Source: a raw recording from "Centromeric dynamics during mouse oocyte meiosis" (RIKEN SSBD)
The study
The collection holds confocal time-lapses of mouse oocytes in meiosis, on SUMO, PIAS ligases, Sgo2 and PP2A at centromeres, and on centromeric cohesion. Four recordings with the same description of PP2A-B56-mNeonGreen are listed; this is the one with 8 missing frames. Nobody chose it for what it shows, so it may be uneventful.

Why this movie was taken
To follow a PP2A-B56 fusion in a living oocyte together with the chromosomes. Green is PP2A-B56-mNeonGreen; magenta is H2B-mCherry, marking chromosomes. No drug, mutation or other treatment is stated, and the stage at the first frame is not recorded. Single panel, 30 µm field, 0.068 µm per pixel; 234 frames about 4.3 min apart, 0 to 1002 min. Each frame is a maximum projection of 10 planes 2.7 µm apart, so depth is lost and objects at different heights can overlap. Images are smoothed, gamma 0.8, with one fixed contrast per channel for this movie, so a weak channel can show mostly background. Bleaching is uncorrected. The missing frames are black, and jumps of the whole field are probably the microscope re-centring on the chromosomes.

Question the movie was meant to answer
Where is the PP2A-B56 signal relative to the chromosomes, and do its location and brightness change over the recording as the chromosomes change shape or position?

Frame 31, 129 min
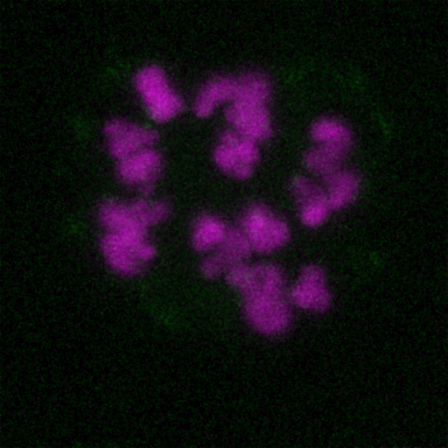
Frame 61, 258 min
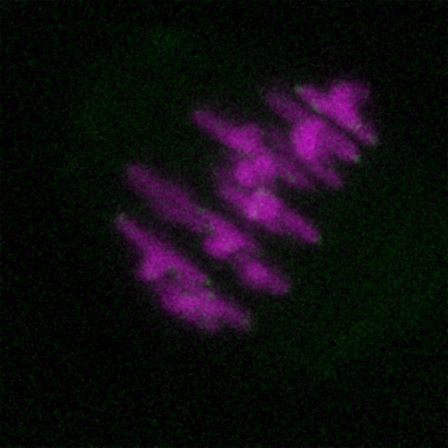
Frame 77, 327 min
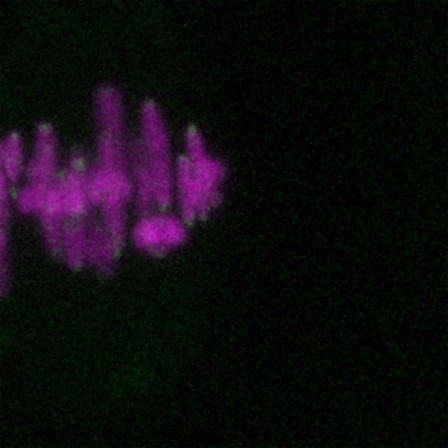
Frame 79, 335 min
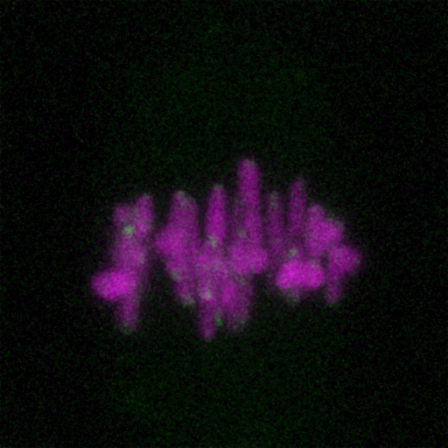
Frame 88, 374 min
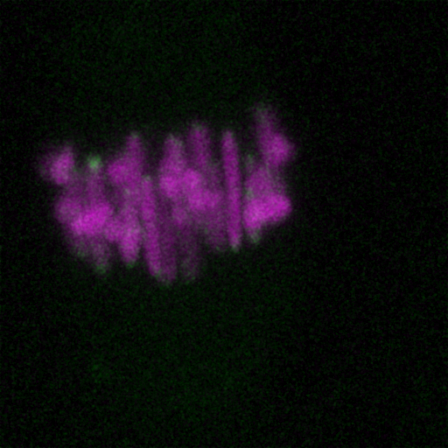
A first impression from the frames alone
PP2A-B56 loads over entire chromosomes through meiosis I, then drops within one interval at anaphase onset. Beyond the expected centromeric foci, the signal on chromosome bodies climbs about sevenfold above its surroundings (138 to 430 min) while H2B and the spindle haze stay nearly level, then falls by about 40% when homologues part. A slow rise with no visible plateau and an abrupt partial loss suggests a cell-cycle-gated chromatin pool. Cdk1-favoured binding to RepoMan is known in human cells and would fit the rise. Rising free fusion protein filling weak sites would fit the rise but would not readily explain the drop. A pool on the arms is notable because arm cohesin is still cut on time.

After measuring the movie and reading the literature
Phosphatase coats oocyte chromosomes, drops at anaphase, returns
In three of three mouse oocytes that could be followed, a fluorescently tagged phosphatase subunit slowly coated whole chromosomes in the first meiotic division, fell by roughly half to two-thirds over tens of minutes from the start of anaphase, and then built up to two to three times its first peak in the second division; what causes this was not tested.

Untested first: nothing in these files perturbs Cdk1, RepoMan or any B56 partner, and there is no mNeonGreen-alone movie. Mechanism is therefore inference, and the source paper could not be opened.

A mouse oocyte protects cohesin at centromeres with PP2A-B56. Here the tagged subunit first appears as puncta on the bivalents, then as a diffuse coat over their bodies. I undid the display gamma, removed the puncta, subtracted the surroundings and divided by H2B.

In three of three oocytes that could be followed, the coat is absent early, thickens with acceleration through meiosis I (0.21, 0.15 and 0.13 per H2B at the peak), falls from homologue separation, and returns in meiosis II to 2.3, 3.0 and 3.1 times the pre-anaphase level. The fourth movie loses its chromosomes before anaphase. Early chromosomes, with full H2B and no green excess, rule out constant bleed-through.

The fall is gentler than the first reader said. In the main movie H2B brightness drops by a third in the same frames as chromosomes spread, so the normalised loss is 28% over two intervals and 58% over about 50 minutes. Average levels 7-12 frames after onset are 0.51, 0.34 and 0.55 of the earlier value. Without background subtraction they are 0.70, 0.46 and 0.57, and the main cell shows no immediate fall. Puncta dip too, then recover to 0.89, 0.68 and 0.97 while arms stay at 0.49, 0.37 and 0.41: the lasting loss, not the early one, is arm-selective. L13 also loses cytoplasmic green at anaphase, so depth may exaggerate its drop. Maximum projection, clipped black levels and focus could therefore alter the size of the fall. They are unlikely to make the same fall and reloading in three cells.

Reloading, which the first reader did not report, supports gating by cell-cycle stage, since accumulation alone would not go up, down and up. Cdk1 is the natural suspect but was not measured. RepoMan fits because in human cells its binding to B56 collapses in anaphase under Cdk1 control (PMC4703885). KIF4A also fits: it carries a B56 motif and moves to the central spindle in mitosis, where bright green appears just after arm loss begins. But that midzone signal exceeds the chromosome pool, and oocyte Kif4 is reported at kinetochores.

Left as new beyond PMC4703885 is the imaged, chromosome-wide course in oocytes, counted in three cells with one date code. Fig S2B of Ding et al. 2018 may already show it. Decisive tests: endogenous tagging, an LxxIxE-blind B56, RepoMan or KIF4A depletion, and acute Cdk1 inhibition in metaphase.

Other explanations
1. KIF4A as carrier (about 0.2). FOR: it has a B56-binding LxxIxE motif, is on chromosome axes in mitosis and at the central spindle in anaphase (abstract), and bright midzone green follows the start of arm loss by 1-2 frames in main and L8. AGAINST: oocyte Kif4 is reported at kinetochores in meiosis I and on spindle microtubules in meiosis II. Midzone signal (about 72 units, saturated) exceeds the whole chromatin pool (about 43), so the cytoplasm must also contribute.
2. SGO2/PP2A spreading to arms (about 0.15). FOR: forced Sgo expression is reported to spread PP2A to arms. AGAINST: no SGO overexpression is stated, homologues part normally in 3 of 3, and SGO2 is normally centromeric.
3. Other chromatin or chromosome-periphery partners (about 0.35 together). The edge-weighted profile in L8 and L13 leaves the periphery open.
4. Accumulating fusion filling weak sites. May set the size of both rises; cannot produce the fall. Near-spindle cytoplasm rises 1.1x (main), 1.4x (L13) and 1.9x (L8) while arms go from about zero to 0.12-0.19.
5. Constant mCherry bleed-through: rejected by early frames. A slowly growing green product on H2B would not fall while H2B stays on the DNA.
6. Projection, focus, background. Explains much of the raw one-interval drop and part of the normalised one, not the re-rise or the arm-puncta difference at 13-18 frames.

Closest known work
Nearest, opened: PMC4703885. In human U2OS cells PP2A-B56 binding to RepoMan is maximal in prometaphase, falls rapidly in anaphase and depends on Cdk1. Same: direction and timing of the loss. Differs: biochemical, mitotic and RepoMan-specific. LEFT AS NEW: an imaged chromosome-wide pool in mouse oocytes that builds over hours, is lowered at anaphase I and reloads above its earlier level in meiosis II.
Other papers opened:
PMC7072534: review of PP2A-B56 in oocyte meiosis I; passages read treat centromere and kinetochore pools.
PMC12357305: review; RepoMan and KIF4A as LxxIxE partners, oocyte pools described as centromeric and kinetochore.
PMC5268449: Kif4 in mouse oocytes, at kinetochores in meiosis I; suggests it could recruit PP2A.
PMC8967304: says Sgo overexpression spreads PP2A to oocyte arms; no dynamics.
PMC12871464: hybrid oocytes with SGO2 along arms fail to separate homologues; here separation is normal.
PMC5612927, PMC8013787, PMC12436617: centromeric protection by Sgo2-PP2A.
Abstracts only: PMC7041678 and PMC7337490, on KIF4A and on passenger-complex transfer to the central spindle.

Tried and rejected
Rejected: 'within one interval' and 'about 40%' after H2B normalisation; 'sevenfold', because the baseline is near zero; constant bleed-through; simple transfer from chromosomes to midzone as a sufficient account; exact repeated frames (none); L6 as an anaphase replicate. Tried and did not help: puncta as a constant internal reference, because they also dip 7-12 frames after onset. The first combined script returned no output and was replaced; part of L13 was cut from the output of a check and re-measured; one search was refused by the limit.

